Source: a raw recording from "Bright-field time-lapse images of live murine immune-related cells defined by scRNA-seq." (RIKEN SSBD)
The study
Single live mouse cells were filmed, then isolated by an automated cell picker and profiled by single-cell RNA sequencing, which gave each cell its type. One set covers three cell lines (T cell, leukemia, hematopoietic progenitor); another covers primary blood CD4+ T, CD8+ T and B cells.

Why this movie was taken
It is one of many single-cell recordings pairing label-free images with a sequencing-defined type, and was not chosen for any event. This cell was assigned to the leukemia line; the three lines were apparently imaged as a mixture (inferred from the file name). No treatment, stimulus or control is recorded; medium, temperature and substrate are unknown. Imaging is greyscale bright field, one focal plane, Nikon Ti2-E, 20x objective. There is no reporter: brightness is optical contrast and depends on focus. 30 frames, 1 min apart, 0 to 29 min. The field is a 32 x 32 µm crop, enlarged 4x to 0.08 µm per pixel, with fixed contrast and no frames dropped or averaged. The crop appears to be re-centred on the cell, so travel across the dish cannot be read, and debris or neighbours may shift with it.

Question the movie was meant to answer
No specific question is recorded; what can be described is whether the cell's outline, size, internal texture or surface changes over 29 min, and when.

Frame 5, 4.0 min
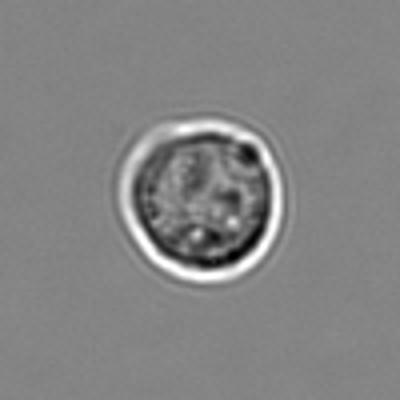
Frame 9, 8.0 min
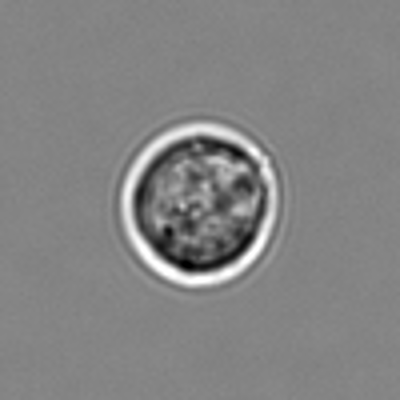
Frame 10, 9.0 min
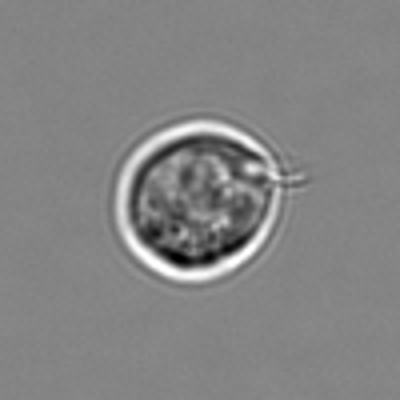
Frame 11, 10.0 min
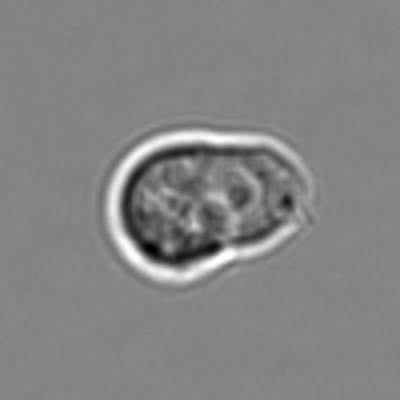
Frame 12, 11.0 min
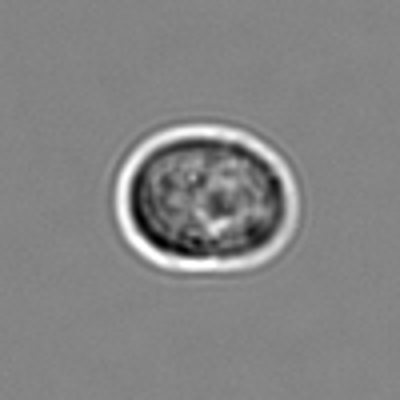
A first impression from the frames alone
The dark subcortical body and the ragged process tend to replace each other, as if one persistent knob were tumbling in and out of profile. Seen: a compact dark body lies under the margin at 4-6 min and probably at 7 min, a kink stands nearby at 8 min and a process at 9 min. The dark body at 15 min is followed by a process at 16 min with only a diffuse patch at its base. A hook at 23 min precedes the process at 24 min, the body returns at 25-27 min without a sharp process, and it turns diffuse at 28 min and is gone at 29 min as the process appears. At 10 min a small dark spot sits at the lobe tip beside short strands. Inference: folded membrane or a uropod-like knob on the upper or lower face would look like a dark body with a pale surround and become a process when rolled to the edge. The round cell could then be continuously polarised, and many of the recorded protrusion and retraction events would be rotations. The notes suggest this for single intervals but not as one rule for the whole movie. The dark knobs kept by other cells of this line make it plausible. Exceptions are 19-22 min, where no clear body precedes the process, and 26 and 28 min, where both are partly present.

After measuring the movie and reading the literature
Dark spot and ragged process: swapping not established
In one mouse leukemia cell a dark spot inside the edge and a ragged surface process come and go and are rarely sharp in the same frame, but so few frames show either that this is about what chance would give, and no evidence here shows that they are one structure turning over.

What would decide the matter, a z-stack with a membrane dye, does not exist, and blind scoring was not possible. The count test that could be run did not establish the alternation.

In this one round mouse leukemia cell, two features come and go: a compact dark body inside the margin (7 of 30 frames) and a ragged process at the edge (7 of 30). Both are real. The first reader proposed one persistent knob, tumbling between face-on and profile.

The seven top frames for each do not overlap, but p is 0.12 (0.06-0.17 across cut-offs). Of three process measures, one gave no correlation, one failed its control, and the third gave rho=-0.39, p=0.035, which favours the reader but came after two others. Only 2 of 5 process onsets directly follow a clear body, and their angles are compatible with chance. In 1 frame, at 28 min, a weaker body and a process are both present, 47 degrees apart.

For one onset rolling can be argued against. From 8 to 9 min the interior texture is still recognisable, just above the null, with a 12-degree turn. At 10 min the cell lengthens by about 3 um and narrows by 0.7-1.0 um, and is round again by 12 min, as a real change of shape would look. The other onsets are undecided: texture matching is mostly at chance, and at 29 min the narrowing is too small to use.

In 3 of 3 other leukemia cells a dark knob or spot and a ragged process are seen together but apart, in at least 18 of 30, at least 15 of 30, and 11 frames (by eye). This shows that such features can be separate in this line, not that they are here: those knobs are outside bulges and that spot is smaller. Against my reading, in plate13_68 frame 11 and plate9_47 frames 5 and 28 a dark-and-bright patch lies at the margin where little or no process is in profile, so a folded process may look partly dark. The one T-cell and one progenitor cell show no such pattern.

I put two separate features at about 50%, one ruffling site that folds or closes at 27%, a tumbling knob at 13% and a focus effect at 10%. The single focal plane could itself make a body appear and vanish. Hidden polarity in round leukemia cells is known (PMC7010256), as are sheets that are hard to read in projection (PMC5614560). The record is silent and no source paper was found.

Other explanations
(1) One ruffling site whose process folds back or closes (fold, or fluid vacuole as in macropinocytosis) and so looks dark for a time. FOR: pale surround or hook at 23 and 27 min (frames 24, 28); plate13_68 frame 11 and plate9_47 frames 5 and 28; the low overlap. AGAINST: no closure is seen at 1 min sampling; in both direct pairs the body comes before the process; angles no better than chance (p=0.11). About 27%. Test needed: fast z-stack or fluid-phase dye, not available.
(2) One persistent knob tumbling in and out of profile. FOR: round cell; texture changes beyond recognition in most intervals; 15-16 min (r=0.37, the null median) cannot exclude rotation. AGAINST: frame 29 coexistence; texture continuity at 8-9 min; narrowing at 10 min; no sharp body or process in spells such as frames 13-15 and 18-22, so persistence is not seen; separate knob and process in 3 of 3 sister cells. About 13%.
(3) Focus effect: ordinary granules passing through focus look dark for a while. FOR: contrast depends on focus; in plate13_68 a spot in the same region looks bright in frames 20-22 (same spot inferred); equal blob scores in all movies. AGAINST: frames 5-7 stable for three frames. About 10%.

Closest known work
Nearest: PMC7010256 (opened at passages). Unstimulated chronic lymphocytic leukemia cells from 2 patients: 12.8% and 5.2% look spherical but carry CD50 and CXCR4 in a polarised pattern. Same: a round leukemia cell can be polarised without showing it. Differs: human cells, markers by imaging flow cytometry, no tumbling or alternation. 
PMC5614560 (opened at passages): HL-60 pseudopods are thin sheets and rosettes, many projecting into liquid or crossing the dorsal surface, not easily identified in 2D projections. Same: view-dependent ragged processes. Differs: 3D fluorescence, no dark body. 
PMC9763939 (opened at passages): B-leukemia and lymphoma lines, some with uropods holding endocytic vesicles, others protruding and oscillating in place. Differs: confined human cells, no rotation claim. 
PMC8355319 (not opened, abstract): macropinosomes from colliding ruffles; a lead for rival 1. 
Left as new: only the untested idea that body and process are one tumbling knob; no paper found reports it, and the evidence here does not establish it.

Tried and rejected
Laplacian and centre-surround body scores were partly caught by the dark rim; the two-eigenvalue Hessian score picks the bodies seen by eye. Process metrics: halo RMS contaminated by halo tilt; outer high-frequency energy failed its positive control; angular high-pass finds frames 17, 25 and 29 but also frame 4. Texture registration is weak at 1 min (null 95% r=0.49): no match is not evidence of tumbling, and the frame 28-29 match (r=0.45) is below null and not used. The argument that body and process lie on the same side was dropped: with two pairs it is p=0.11. Blob scores are not comparable between cells. Projection: a single-plane bright-field image merges upper and lower surfaces and reverses contrast with focus, so it could itself produce a body that appears and vanishes; re-centring cannot create it, and no frames were averaged or dropped. 1 min sampling misses the transitions.

